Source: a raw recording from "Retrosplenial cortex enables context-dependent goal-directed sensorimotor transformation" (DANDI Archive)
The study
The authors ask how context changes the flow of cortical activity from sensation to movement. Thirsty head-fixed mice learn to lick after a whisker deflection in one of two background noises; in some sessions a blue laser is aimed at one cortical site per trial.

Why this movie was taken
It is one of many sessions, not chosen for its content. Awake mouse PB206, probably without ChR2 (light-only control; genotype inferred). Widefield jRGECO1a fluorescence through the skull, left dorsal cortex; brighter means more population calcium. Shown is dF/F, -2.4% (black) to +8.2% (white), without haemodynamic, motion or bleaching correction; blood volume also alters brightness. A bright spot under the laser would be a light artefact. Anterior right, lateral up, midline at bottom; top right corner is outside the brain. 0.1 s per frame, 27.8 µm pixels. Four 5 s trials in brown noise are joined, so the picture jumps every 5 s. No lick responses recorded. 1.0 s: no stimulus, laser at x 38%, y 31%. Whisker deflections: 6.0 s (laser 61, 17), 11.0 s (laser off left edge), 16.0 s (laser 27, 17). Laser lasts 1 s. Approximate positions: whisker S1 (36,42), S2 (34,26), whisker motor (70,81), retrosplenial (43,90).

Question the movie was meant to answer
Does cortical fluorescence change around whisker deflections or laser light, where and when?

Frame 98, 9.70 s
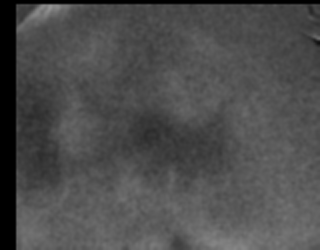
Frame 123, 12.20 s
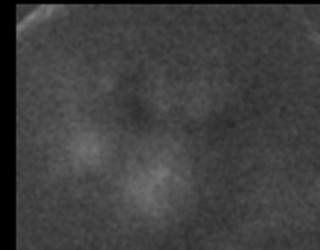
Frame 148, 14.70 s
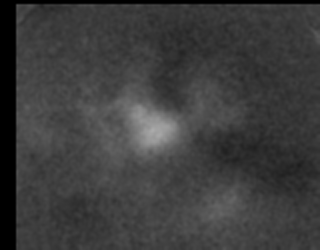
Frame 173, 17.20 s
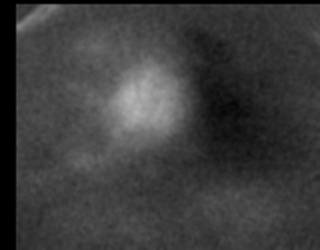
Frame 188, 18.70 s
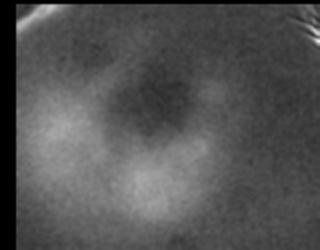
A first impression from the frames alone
The same three-site network appears in both polarities: co-active at 11.3-11.9 s, co-suppressed at 16.4 s. At 11.3 and 11.9 s three discrete foci are raised together. At 16.4 s three discrete holes lie at nearly the same places: a deep round one anterior to S1, a small posteromedial one and a frontal one. At 17.2 s a large S1-centred focus comes with weak rises near the other two sites. Neurons in connected sensory, parietal and frontal cortex may gain and lose drive as one unit, from shared thalamic input or long-range cortical loops. Compact distant sites are hard to explain by bulk movement, and the notes describe them mostly one at a time. The match is by eye, in few frames.

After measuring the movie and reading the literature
Two linked touch–motor cortex spots, not three
In awake mice, a patch of touch cortex and a patch of frontal cortex brighten and darken together, as touch and motor areas are known to do, while the supposed third patch farther back does not reliably join them.

The three-site unit that the first reader proposed does not hold up, but two of its sites form a real pair. What could not be tested comes first: there is no haemodynamic channel, no motion regression and no full session, so the cause of the coupling is inference.

Cortical areas for touch and movement are wired in matched pairs, and in awake mice their activity rises and falls together. The reader saw something larger: anterior somatosensory, posteromedial and frontal spots bright together at 11.3-11.9 s and dark together at 16.4 s. The spots exist and nearly coincide. Yet with the large anterior site masked, frames 114 and 165 are barely opposite (-0.10), and seven frames from other moments are as opposite or more.

The time courses separate the sites. The posteromedial site peaks at 12.0-12.2 s while the anterior site falls, and in the last trial a posterior hole is present before the anterior trough. That trough is a brief low between swings of several per cent. With a percentile baseline and 0.1 s averaging it cannot be called suppression.

Outside laser periods the anterior and frontal sites correlate at 0.79 in local contrast; the posteromedial site correlates with neither (-0.10, 0.00), and triple rises and dips occur at chance. Choosing the frontal partner in three trials and testing the fourth, the pair holds in 6 of 6 movies from four mice (r = 0.43-0.76, all above the time-shift null), although one of 24 trials is near zero and a fixed frontal pixel fails in two movies. In the main movie the link is equal for rises and dips (0.51, 0.50). It is lopsided in two other movies and weak in one. As the seed moves back to whisker cortex, the frontal partner moves toward the midline in 5 of 6 movies. Smoothing and local filtering are far too narrow to link these sites.

Some results go the other way. In the last trial after deflection, the anterior and posteromedial sites do correlate (+0.57), but the other two deflection trials give -0.17 and -0.15. With the posterior site free to move, two other movies slightly exceed their null. A link present only after some deflections therefore survives at about 4%.

The pair itself is known physiology. Murphy 2016 describes islands of motor co-activation for barrel seeds in awake mice, a 2017 study links barrel spiking to barrel and motor maps, and the source paper reports spontaneous sensory-motor seed correlations. What is added here is only the two-polarity check, which any linear coupling predicts. Axons between the areas or shared thalamic input could both produce it; neither was tested. The fast component in the main movie argues against blood volume.

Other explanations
1. A persistent three-site unit gaining and losing drive together: about 2%. For: co-location in frames 114, 120, 165; raw correlations positive for all pairs, as expected from the common signal; two marginal held-out posterior correlations. Against: A-PM local correlation near zero, chance triple coincidences, held-out -0.08 in the main movie.
2. A three-site unit only in some post-deflection periods: about 4%. For: last trial A-PM +0.57, pooled main PM-FR +0.43. Against: the other two main-movie deflection trials are -0.17 and -0.15, other6 is -0.62 and -0.78; a posterior hole precedes A's trough. Only 16 frames per trial, under laser light.
3. Blood-volume co-fluctuation making the A-FR pair: about 5%. For: no correction applied. Against: fast component kept, compact partner that shifts with the seed in 5 of 6 movies.
4. Movement, laser light or processing: about 4%. Laser frames were excluded from the main tests. Trial joins, 25th-percentile baseline and 0.1 s averaging could turn fast swings into apparent suppression, but 0.8 px smoothing and the 25 px local filter cannot link sites 126 px apart.
5. True suppression at 16.4 s: cannot be told from a trough. No spectral peak for a rhythmic discharge up to 5 Hz, though averaging to 10 Hz hides or aliases faster rhythms.

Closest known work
Nearest: PMC4909937 (opened, passages), Murphy 2016: awake GCaMP6 mice; barrel-cortex seeds show islands of remote co-activation in motor cortex. Same phenomenon as the A-frontal pair; differs in indicator and in having no sign split in the passages read.
PMC13313688 (source, opened in part): same kind of data; spontaneous correlation of sensory with motor areas; fixed target seeds.
PMC5328594 (opened, passages), 2017: barrel neurons' spikes map onto barrel and motor cortex in GCaMP, described as consensus networks reflecting monosynaptic cortical projections; thalamic neurons predict and report cycles of wide-scale cortical inhibition and excitation. It cites Mohajerani 2013 and Vanni & Murphy 2014 (not opened; searches 25 and 26 did not return them).
PMC5648115 (not opened, title and opening only): calcium functional connectivity in anaesthetised and awake mice.
Left as new: only the check that the pair holds for both rises and dips, which a linear coupling predicts.

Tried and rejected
Whole-map sign inversion of frames 114/120 and 165: fails outside site A. Seed maps with global-signal regression: A-PM -0.23 to -0.57, which regression can bias negative, so repeated with local contrast: -0.17 to +0.02. Best-partner correlations were selected and then tested on the same frames, so they were replaced by held-out ones. Triple-coincidence counts against circular shifts: chance. Fast-only signal at fixed pixels: A-FR 0.55, 0.63, 0.59, 0.11, -0.04, 0.28, so the fixed pixel fails in other3 and other4. All frames with laser included: same answer for main. Spectral search for a discharge rhythm: no peak. Spike-wave literature: nothing closer. Not done: non-negative factorisation, full sessions, haemodynamic or motion regression (raw channels not available).

